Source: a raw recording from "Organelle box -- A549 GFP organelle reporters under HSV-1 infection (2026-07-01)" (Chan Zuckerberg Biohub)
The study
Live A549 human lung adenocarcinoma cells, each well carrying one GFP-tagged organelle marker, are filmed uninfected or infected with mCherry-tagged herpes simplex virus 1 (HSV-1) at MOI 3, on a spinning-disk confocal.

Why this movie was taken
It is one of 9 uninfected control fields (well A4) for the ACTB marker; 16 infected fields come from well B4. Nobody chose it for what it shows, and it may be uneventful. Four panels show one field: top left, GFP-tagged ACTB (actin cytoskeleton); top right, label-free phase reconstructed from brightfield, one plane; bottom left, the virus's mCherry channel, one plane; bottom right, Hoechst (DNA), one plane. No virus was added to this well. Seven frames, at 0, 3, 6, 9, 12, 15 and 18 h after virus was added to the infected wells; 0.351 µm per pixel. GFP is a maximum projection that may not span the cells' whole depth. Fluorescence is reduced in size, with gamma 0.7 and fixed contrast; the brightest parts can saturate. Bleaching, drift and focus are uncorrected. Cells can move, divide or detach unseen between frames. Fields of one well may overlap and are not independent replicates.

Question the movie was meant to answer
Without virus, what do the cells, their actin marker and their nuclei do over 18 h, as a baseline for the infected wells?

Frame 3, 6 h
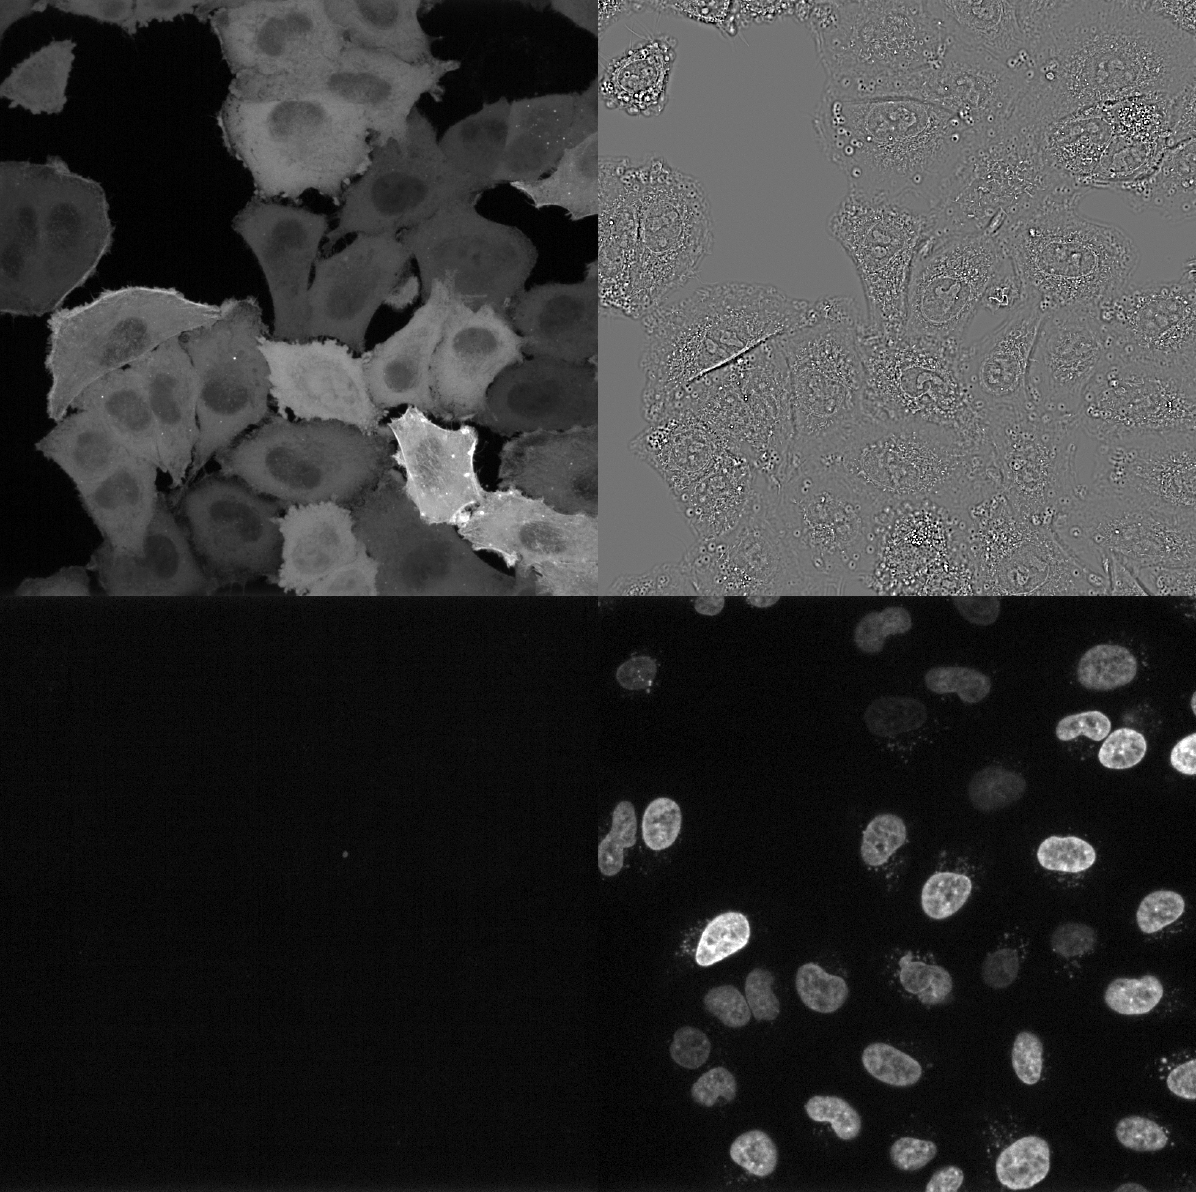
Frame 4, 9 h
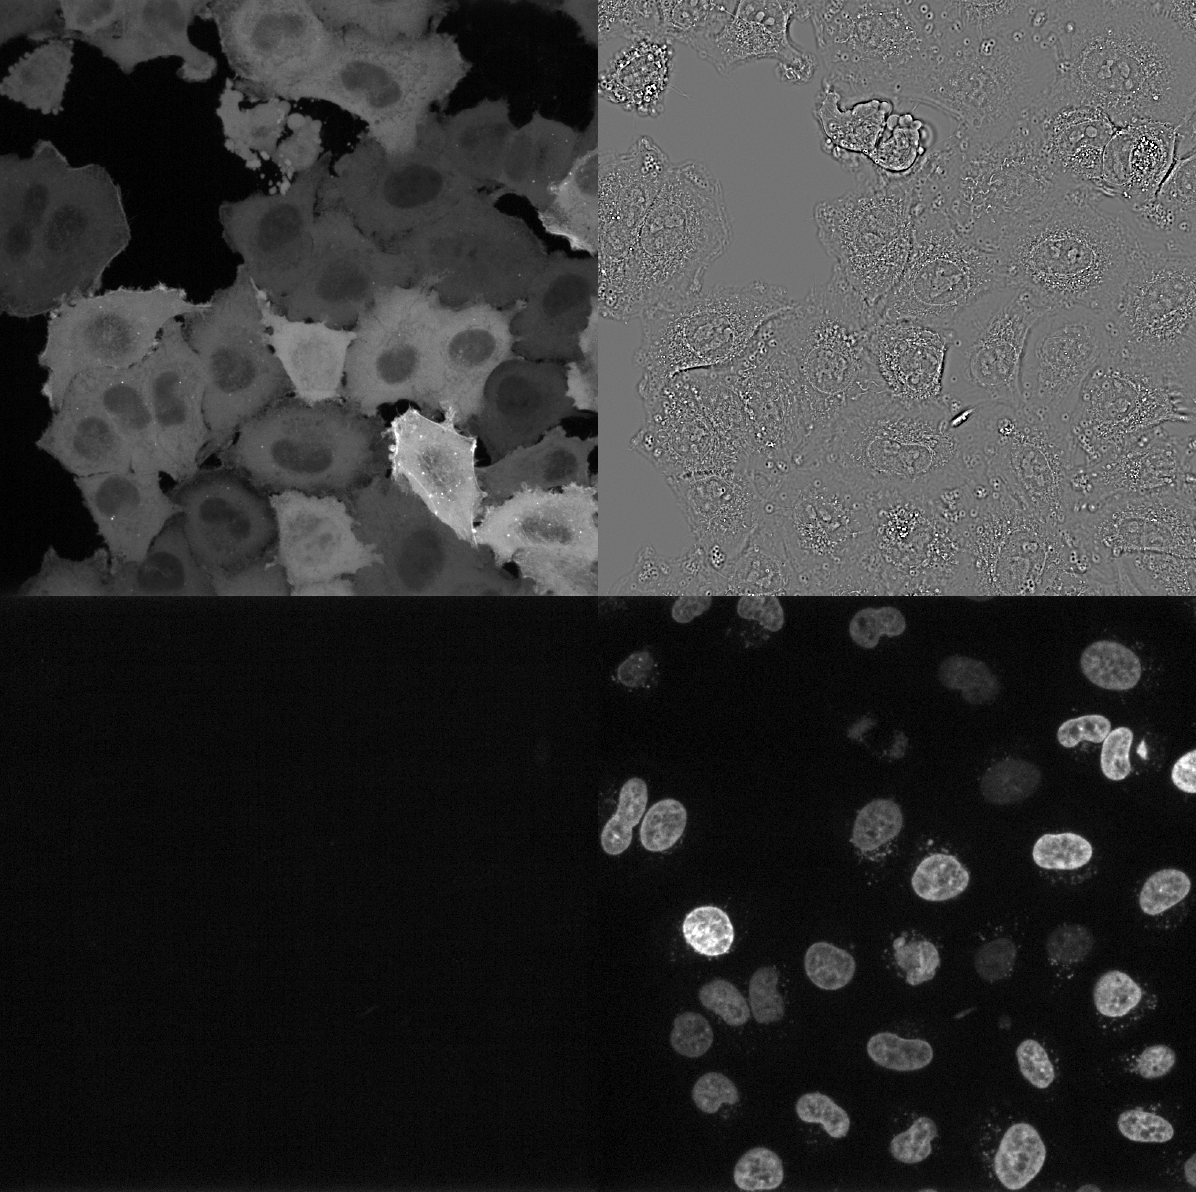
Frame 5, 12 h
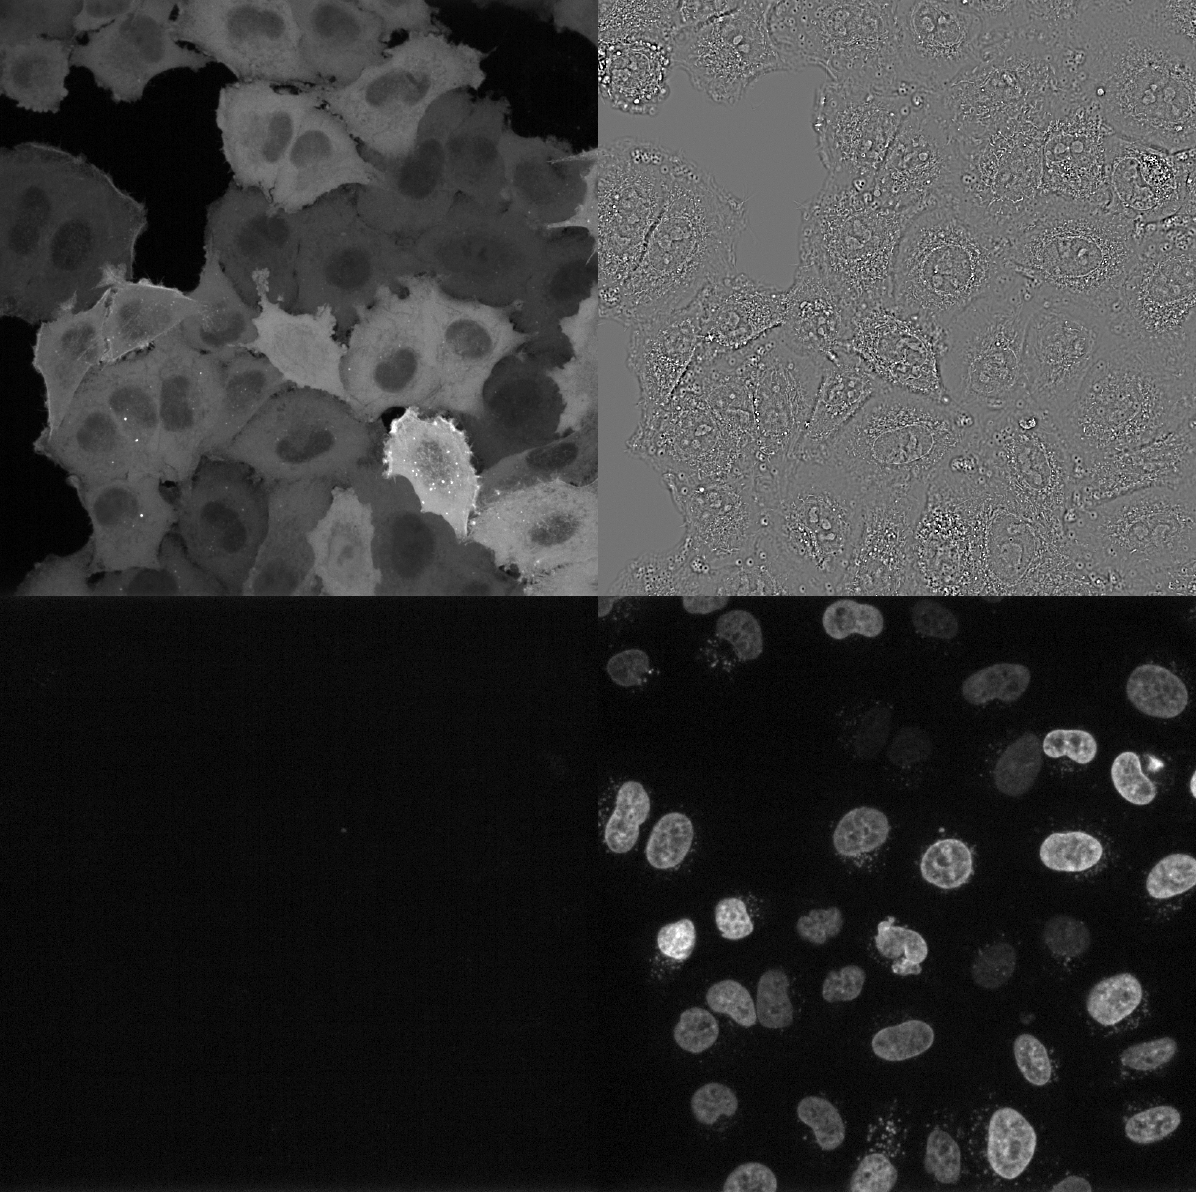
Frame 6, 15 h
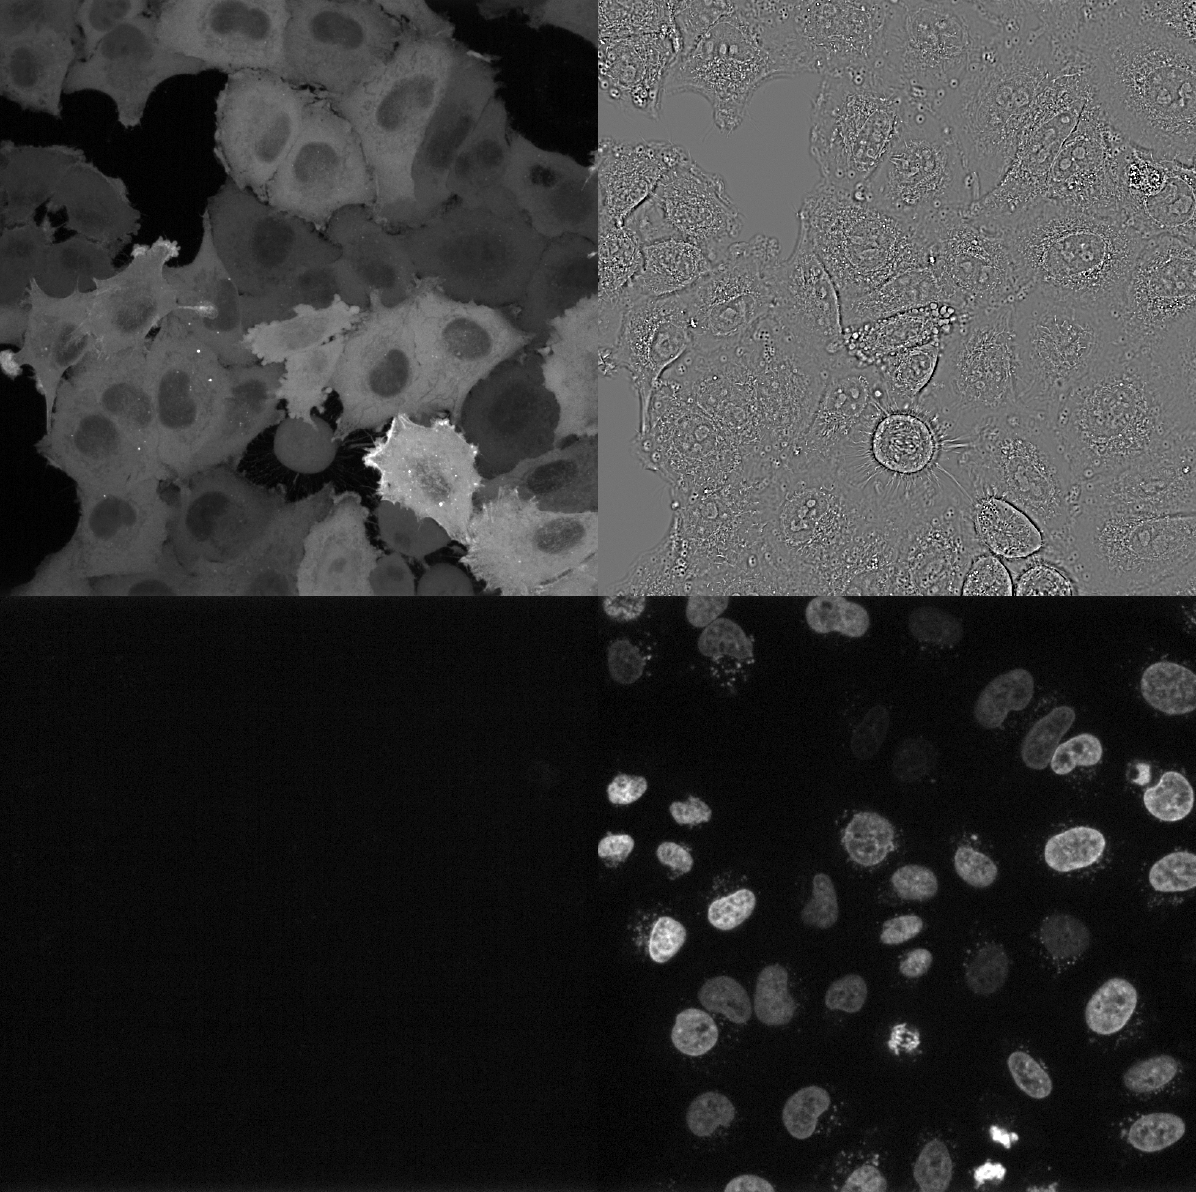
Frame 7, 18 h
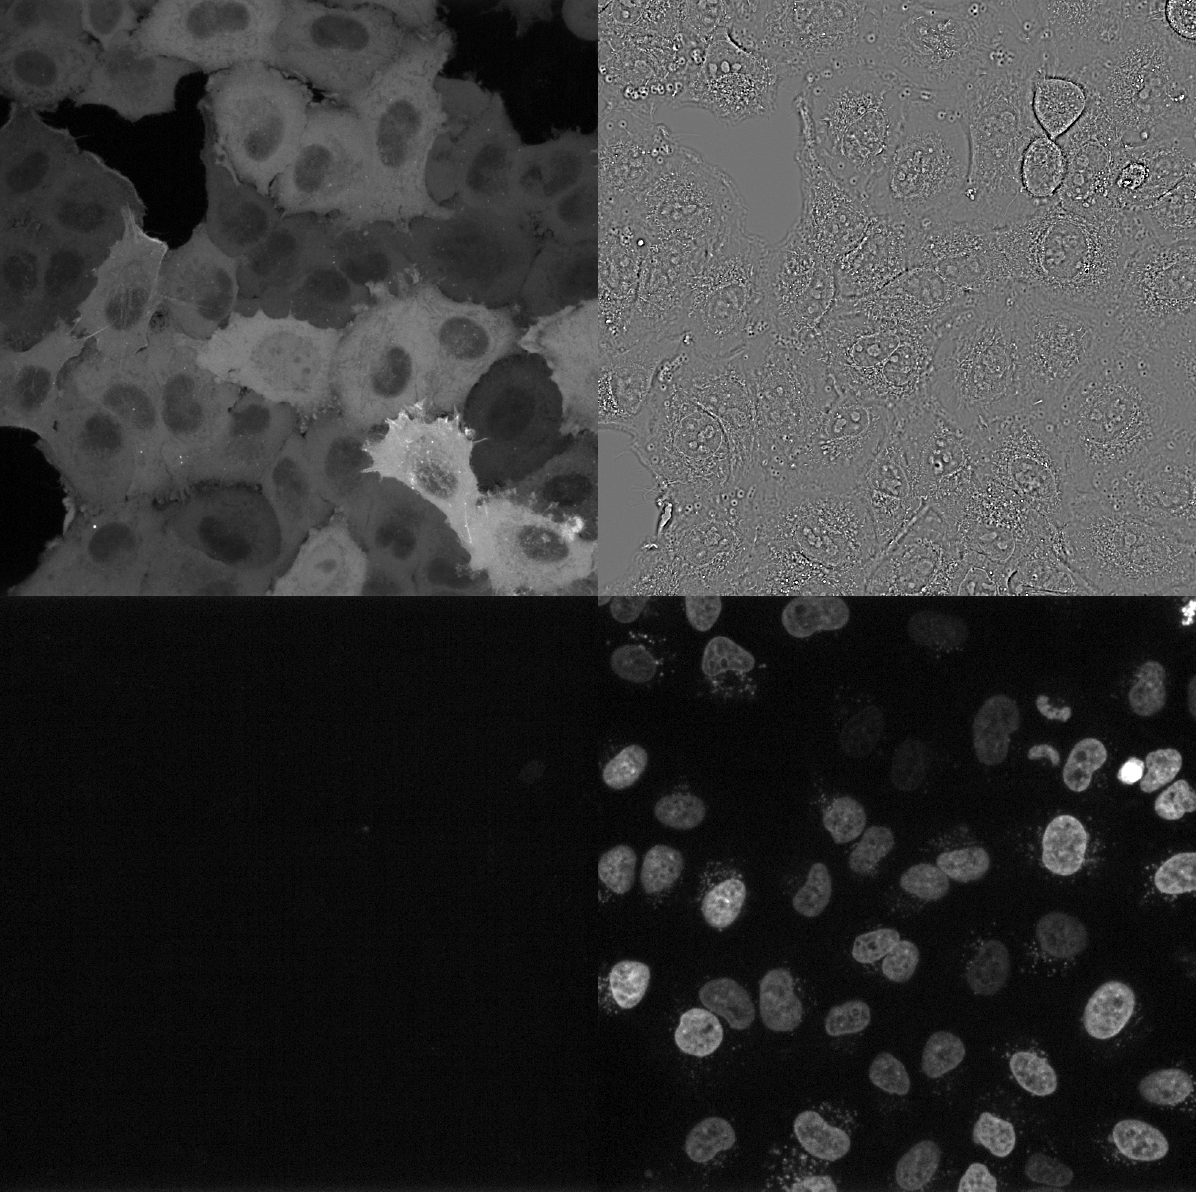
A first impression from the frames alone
Round, rim-stained nuclei appear one frame before division and could mimic viral chromatin margination. Seen: the fan cell's elongated nucleus is round and coarse-textured at 9 h and is a pair by 12 h. The gap-filling cell's nucleus is round at 12 h, with a bright Hoechst rim and a central spot, and is a pair by 15 h. The central nucleus is round and textured at 15 h and probably a pair by 18 h; the kidney nucleus also became rounder and larger before its probable division. Known: late G2/prophase nuclei swell, round and condense chromatin along the envelope; HSV-1 also enlarges nuclei and pushes chromatin to the rim. Inference: rounding with a rim forecasts division within about 3 h here, and would be a false positive for infection in a rim-based score.

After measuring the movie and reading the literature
Nuclei round up before division; rim mimicry fails
In four fields of one uninfected A549 well, 18 of 32 nuclei that had become a pair three hours later were nearly round beforehand, but only 1 of 44 dividing nuclei had a DNA rim as strong as most intact late herpes-infected nuclei.

Two tests that the claim needs cannot be run: a Hoechst z-stack for the rim, and a cell-cycle reporter at short intervals. A third, whether shape or rim predicts division better than area alone, came out against it: held-out AUC is 0.82 for area and no better with roundness or rim added (44 mothers, 748 non-dividing nucleus-frames, four control fields of one well).

The reader's four nuclei do round up and all four become pairs. The rim clearly rose in only one of them, the gap-filling cell. It fell in the fan nucleus and was already strong in the kidney nucleus before it rounded.

Roundness carries information among large nuclei. Axis ratio exceeds 0.8 in 18 of 32 mothers that are a pair 3 h later, against 43 of 304 large non-dividing nucleus-frames. These nuclei rounded without enlarging. A pair-finder that ignores roundness gives a weaker but similar result (20 pairs, AUC 0.76), and one row per track gives 0.82 (0.73-0.89). One field, A_4_4, is weak. Roundness is not specific: 22 of 38 large round nuclei did not divide.

Of 12 mothers caught in mitosis 3 h later, 1 was this round. I infer that rounding comes late in the window, so it cannot forecast every division within 3 h; but 12 is few, and two fields show little contrast. Late G2/prophase rounding is the likely cause and was not tested directly. The cells looked at are still spread in actin-GFP.

The rim does not mark division: 1.21 in pair mothers, 1.25 in the mitotic group, 1.20 in large non-dividers. It increases with area, which probably explains why pre-division nuclei look rimmed in one plane.

The infected wells are the positive control. At 15-18 h, 34 of 39 large convex mCherry-positive nuclei exceed a rim ratio of 1.5, against 1 of 44 dividers and 15 of 516 comparable controls. I chose that restriction after the unrestricted comparison gave only AUC 0.70; fragmented and lobed infected nuclei are poorly scored by a rim ratio. So dividers are rare false positives for a strict rim score in late infection. Early infection is open: few positive nuclei, and rims also occur in nuclei below my mCherry threshold.

The record has no paper. The nearest paper opened, PMC10338514, reports nuclear shape changes and slightly falling area at prophase entry; PMC6832731 covers HSV-1 margination. What remains new is a modest count in A549 and the direct comparison. Limits: single-plane Hoechst in which tilt or focus could alter outline and rim, manual labels, 3 h spacing, one control well.

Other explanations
1. The apparent rim is a size/focal-plane effect: rim correlates with area (r=0.37), and its advantage disappears in size-matched nuclei (p=0.14). Likely (75%); a Hoechst z-stack is needed and does not exist.
2. Real condensation at the envelope in some cells, e.g. the 12 h gap-filler (rim 1.43, CV 0.28). About 50% for that nucleus; 4/44 dividers exceed 1.4 against 52/748 controls, so no general enrichment is shown.
3. Roundness is only large size: against it, area was flat while AR rose, and the AR difference holds against controls >=200 µm2.
4. Annotation bias: roundness-blind calling gives a smaller effect (AUC 0.76 rather than 0.83), so some inflation is possible; the finding itself survives.
5. Hidden infection of the controls: mean mCherry stays at background (9-12 grey levels) and no control nucleus exceeded the mCherry threshold.
6. Confusion in early infection: not excluded (25%). At 9 h large positive nuclei number only 5 (5/5 with rim >1.5); at 12 h 7/13 exceed 1.5 (AUC 0.88). Rims >1.5 also occur in infected-well nuclei below my mCherry threshold (4/12 at 9 h, 6/6 at 12 h), so mCherry is an imperfect truth label.

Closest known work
Nearest opened: PMC10338514 (passages read). HeLa nuclear area grows through interphase and slightly falls on entry to prophase; shape fluctuations rise in late G2/early prophase. Same: shape changes without swelling just before mitosis. Differs: fluctuations within nuclei, not roundness tested against later division; no virus. What is left as new is small: roundness counts against later division in A549, and the side-by-side rim comparison with HSV-1 nuclei.
PMC10978034 (passages read): review of G2-M nuclear mechanics; says early prophase comes with an increase in cell and nuclear size (passage cut off), which differs from the flat 2D area here. No roundness score found in the passages.
PMC10791920 (passages read): nuclear and cell eccentricity and nuclear reorientation through prophase in RPE-1, U2-OS, MDA-MB-468 on micropatterns. Differs in cells and question.
PMC6832731 (passages read): HSV-1 chromatin margination; Vero nuclear volume 690 to about 1000 µm3 by 12-16 hpi. Same infection phenotype; no mitotic comparison in the passages.
Not opened, abstracts only: PMC13434721 (condensation raises envelope tension), PMC5378911, PMC5473834, PMC8673650 (HSV-1 margination). No paper comparing premitotic and HSV-1 nuclei was found in openly licensed titles/abstracts.

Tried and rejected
Against or weakening my reading: shape and rim add nothing to area over all nuclei; 22 of 38 large round nuclei did not divide; unrestricted infected-vs-divider rim AUC only 0.70; the roundness effect shrinks to AUC 0.76 with roundness-blind calling; A_4_4 is weak and the mitotic-vs-pair contrast is small in A_4_4 and A_4_0. Without main that contrast is p=0.045. Mitotic-group mothers were slightly larger than pair mothers (270 vs 249 µm2, p=0.02), and non-dividers also became slightly rounder (AR +0.024) and more rimmed (+0.034).
Rejected: swelling before division (area flat), texture CV (0.56), rim at matched size (p=0.14). First segmentation script crashed and was fixed. A_4_4 frame 1 excluded as ambiguous.
Not done: the 5 control fields that were not supplied, divisions in infected fields. Cannot be done here: z-stack test, cyclin B1/FUCCI at 5-10 min.
Projection/display: Hoechst is one plane, not a projection, so tilt and focus can alter both outline and rim; gamma was undone, but clipping, 8-bit depth and image reduction remain; GFP is a projection and was only looked at. The 3 h sampling, not the pixels, sets the limit on timing.

